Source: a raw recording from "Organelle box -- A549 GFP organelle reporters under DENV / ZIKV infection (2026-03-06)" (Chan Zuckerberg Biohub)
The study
Live human A549 lung adenocarcinoma cells, each well carrying one GFP-tagged organelle marker, were imaged in 3D every 6 h on a spinning-disk confocal: two uninfected wells, one Dengue-infected and one Zika-infected well per marker. The collection allows organelles and cell form to be compared across conditions.

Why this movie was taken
It is one of 8 fields of the Zika well D4 for ATG101, a marker for autophagosome formation sites; it was not chosen for what it shows. Left: GFP-ATG101, maximum projection, which may not span the whole cell depth, reduced in size, gamma 0.7; the brightest parts can saturate. Right: label-free phase reconstructed from brightfield, one plane. Scale 0.353 µm per pixel. Four frames, at 0, 6, 12 and 18 h after the first; filming began a few hours after virus was added, dose and exact delay not given. No channel reports which cells are infected. Cells can move, divide or detach unseen between frames. No bleaching, drift or focus correction. Fields of one well may overlap and are not independent replicates. Uninfected (A4, B4) and Dengue (C4) movies share layout and contrast.

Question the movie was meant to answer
Do the distribution and brightness of GFP-ATG101, and the number and form of the cells, change over 18 h in a Zika-infected well, and how does this compare with uninfected wells?

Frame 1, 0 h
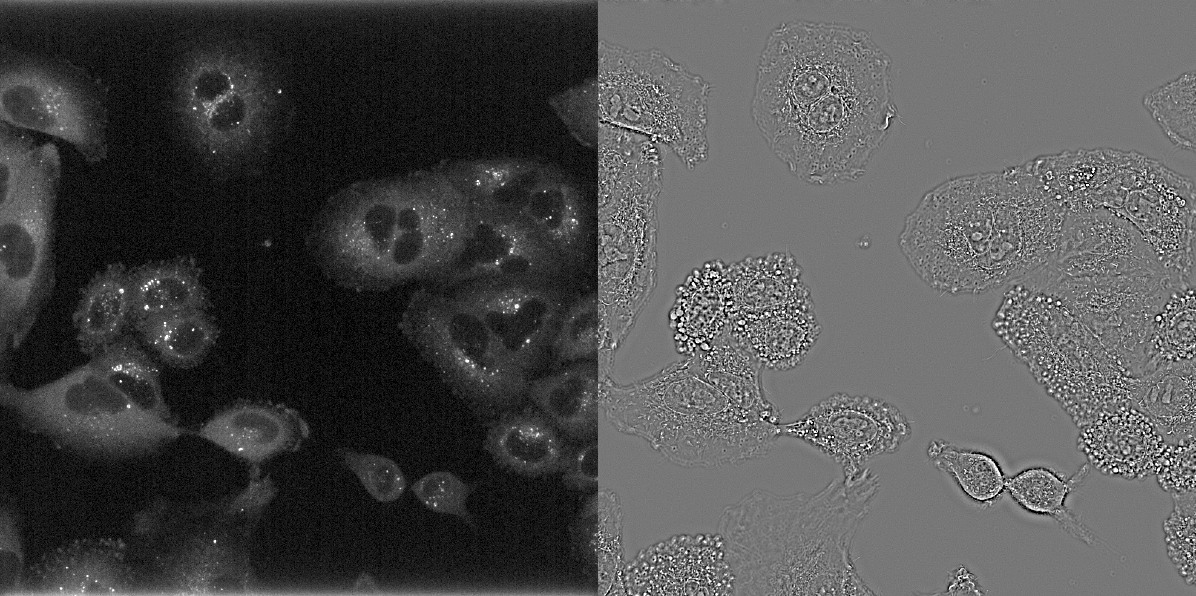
These A549 lung epithelial cells carry GFP on ATG101, which pairs with ATG13 and stabilises it within the ULK1-FIP200 complex that starts autophagy. In fed cells this complex is mostly dispersed in the cytosol. Starvation or stress, by relieving mTORC1 inhibition, gathers it into short-lived puncta on the ER, where phagophores form. Zika virus replicates on ER membranes, and in other cell types its NS4A and NS4B proteins suppress Akt-mTOR signalling and induce autophagy, so the experiment asks whether initiation sites and cell health change as infection proceeds.

A few hours after virus addition, most ATG101 is still cytosolic, forming a haze that largely spares the nuclei. Cells already differ: spread cells hold mainly fine puncta, whereas several compact, granular cells with beaded margins contain large, bright clusters beside the nucleus. Small puncta could be initiation sites; the largest bodies may instead be aggregates or autofluorescent lysosomes, and one frame cannot give their lifetime or autophagic flux. One isolated spread cell has two nuclei with puncta gathered between them, and two small, tapered cells joined end to end are probably recent daughters. The granular cells may be stressed, but without an infection marker or earlier frame, this cannot be attributed to Zika.

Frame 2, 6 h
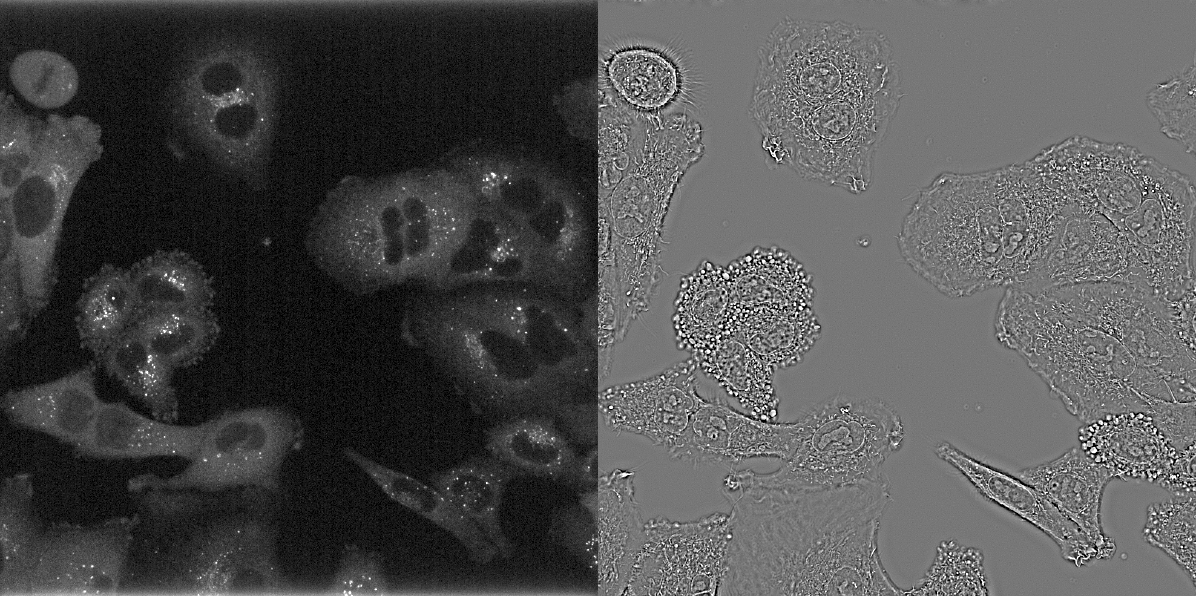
Cells in this Zika-exposed well are still cycling and rearranging, with no loss or general rise in ATG101 puncta: bright ones stay near 4 per 1,000 µm² of cell. At the upper left, a cell has rounded up on retraction fibres. A dark central bar, probably its metaphase plate, excludes ATG101, which is otherwise diffuse with few puncta. In other cells CDK1 represses autophagosome formation in mitosis (PMC7138195), though another study reports diffuse ULK1 and ATG13 with CDK1 promoting autophagy (PMC7282624), so diffuseness alone does not settle flux. Below the granular group, the large spread cell has probably divided unseen: two adjoining cells now hold one nucleus each, with puncta on opposite outer sides. The two tapered cells have elongated and spread, one lying alongside the other.

The granular cells survive, and a neighbour that was mostly smooth-edged has joined the trio and become beaded itself. Their bright bodies now form tighter, finer juxtanuclear clusters, probably near the microtubule-organising centre; lysosomes would cluster similarly. Meanwhile the elongated beaded cell beside the right-hand group has become flatter and smoother. Beading is therefore gained by one cell as it is lost by another, so it looks like a changeable adhesion or stress state and need not signal impending death. None of this identifies infected cells.

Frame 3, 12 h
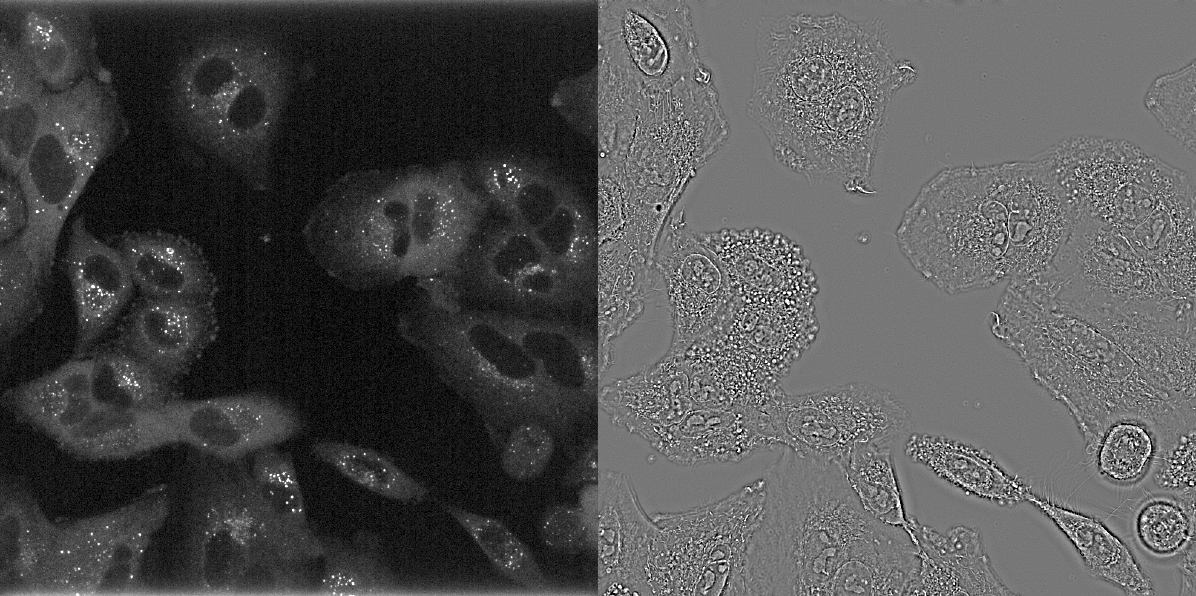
ATG101 is beginning to concentrate into brighter puncta in many cells of this Zika-exposed well, while its cytosolic haze is unchanged. Bright puncta rise from about 4 to nearly 7 per 1,000 µm² of cell, but all detectable puncta increase far less, so existing sites or bodies have mainly brightened or enlarged. More initiation would do this, as would slower clearance or aggregation.

Where the metaphase cell stood, a compact, partly spread cell now carries a juxtanuclear cluster. It is probably a daughter with puncta re-formed after mitosis, though the division went unseen. The granular group is loosening: its left member appears to have flattened into a smooth, angular cell that keeps large bright bodies, and the lowest now lies against the spread pair. Beading and bright bodies are thus separable. One granular cell holds a ring-shaped body, perhaps an enlarged endolysosome.

At lower right, two previously beaded or granular cells have rounded up on retraction fibres. In the upper one, the juxtanuclear cluster has given way to scattered small puncta and ATG101 now fills the centre where the nucleus had excluded it, as expected if the nuclear envelope has broken down. Mitosis is likely, though no plate is visible. The two tapered cells have moved apart, still linked by a thin process. The isolated binucleate cell persists undivided.

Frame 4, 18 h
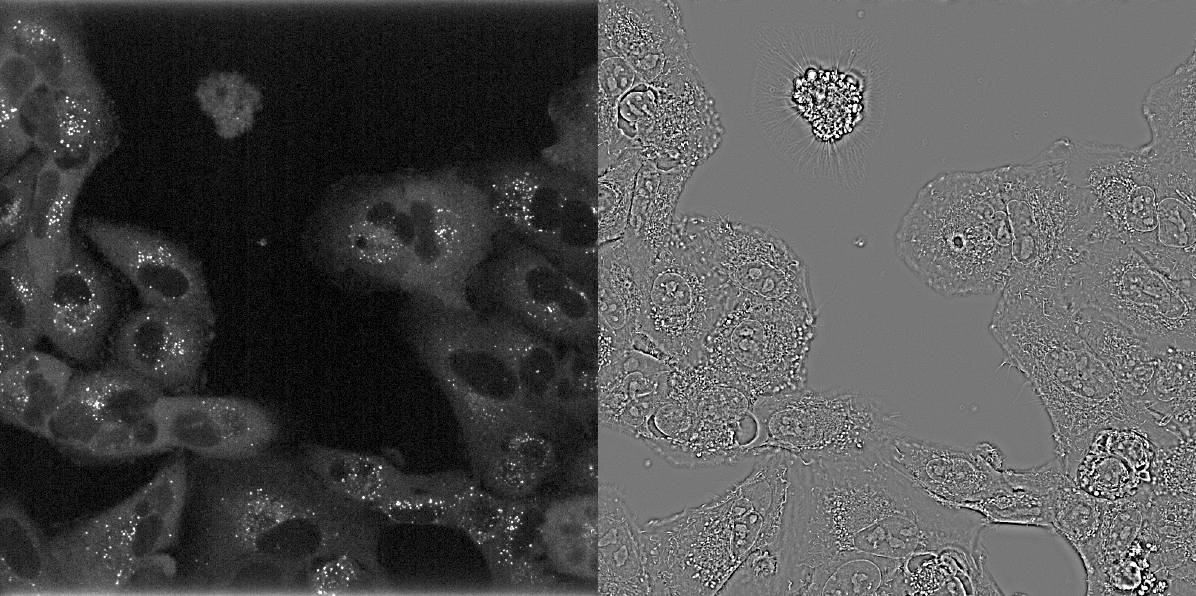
ATG101 concentrates further into bright puncta, now about 9 per 1,000 µm² of cell against nearly 7 at 12 h, while its haze stays constant. The rise spans spread, tapered and formerly granular cells, so it is not tied to one cell form. It fits more initiation sites or slower turnover, and stills cannot separate these.

The upper rounded cell at lower right now consists of two tightly apposed, beaded compartments, each with a nucleus ringed by ATG101 puncta. These are probably daughters, strengthening the mitotic reading, although one cell lying in another is possible. Near the second rounded cell's position a spread cell lies beside a small, refractile, blebbed body, probably a dying cell or debris.

The isolated binucleate cell has collapsed into a lobed, blebbed mass on retraction fibres, with diffuse ATG101 and almost no puncta. This is probably apoptosis-like death; retained cytosolic GFP argues against complete membrane rupture, and entry into mitosis with strong blebbing cannot be excluded.

Clear, ATG101-poor gaps have also opened as crescents in several places. At the upper left and in the spread pair they curve around nucleus-bearing bodies, and the pair also has one round space about 8 µm wide. Partly engulfed or overlapping cells would explain crescents around nuclei better than the ER-derived vacuoles known from Zika infection (PMC6971992), though the round space could be a vacuole. The granular group has largely lost its beading and spread while keeping its juxtanuclear puncta. Nothing here identifies infected cells.

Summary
ATG101 stabilises ATG13 in the ULK1-FIP200 complex, which is largely cytosolic until stress or starvation gathers it at sites of phagophore formation. At 0 h these A549 cells held diffuse ATG101 plus fine puncta, while compact, beaded cells held larger bright bodies beside the nucleus. Bright puncta then rose from about 4 per 1,000 µm² of cell at 0 and 6 h to nearly 7 at 12 h and 9 at 18 h. Haze was unchanged and all detectable puncta rose only slightly, so puncta mainly brightened or enlarged. At 6 h a rounded cell, probably in metaphase, had diffuse ATG101 and few puncta; by 12 h a probable daughter carried a juxtanuclear cluster. Beading was gained by one cell as others lost it, and cells that flattened kept their bright puncta. Two beaded or granular cells rounded at 12 h; by 18 h one had become two apposed nucleated compartments, probably daughters, and a refractile blebbed body lay near the other's position. The isolated binucleate cell had collapsed, probably dying, and crescent-shaped gaps had opened around several nucleus-bearing bodies.

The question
Partly yes. ATG101 brightness as haze does not change, but its distribution does: bright puncta per cell area roughly double by 18 h, unevenly between cells. Two other fields of the same Zika well, one of which overlaps this one, also rise (1.6- to 2-fold), whereas three uninfected fields from two wells change little (1.0- to 1.2-fold, ending near 6 to 7). This is a difference between one infected well and two uninfected wells, so well effects, cell thickness or projection depth remain possible and it cannot be assigned to Zika. Cell cover rises from about 58% to 70%, as it also does in the uninfected fields, so there is no widespread loss. Beading and blebbed cells also occur without virus. The movie cannot say which cells are infected, and uninfected A549 death rates were not counted.

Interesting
1. Bright puncta increase from 12 h in three fields of the Zika well but scarcely in three uninfected fields. I am fairly confident of the measurement, less of the cause: more initiation, slower turnover or aggregation would all fit. Repeat in several wells with viral antigen staining, and image FIP200, WIPI2 and LAMP1 every minute, with untagged cells for autofluorescence.

2. Crescent gaps at 18 h curve around nucleus-bearing bodies, and a similar gap in an overlapping Zika field surrounds a whole small cell. Cell-in-cell engulfment or overlap seems more likely than ER vacuoles, with moderate confidence. No equally thick gaps were obvious at 18 h in the uninfected fields, though cell overlap occurs there. Score blind in 3D with membrane, ER and LAMP1 labels.

3. A beaded cell with a juxtanuclear cluster rounded, scattered its puncta and lost its nuclear shadow, then became two nucleated compartments with perinuclear puncta. Beaded cells can probably therefore divide, and puncta clusters disperse and re-form around mitosis. Confidence is moderate for one cell. Follow many with DNA and caspase reporters at five-minute intervals, which would also settle whether the collapsed binucleate cell died.

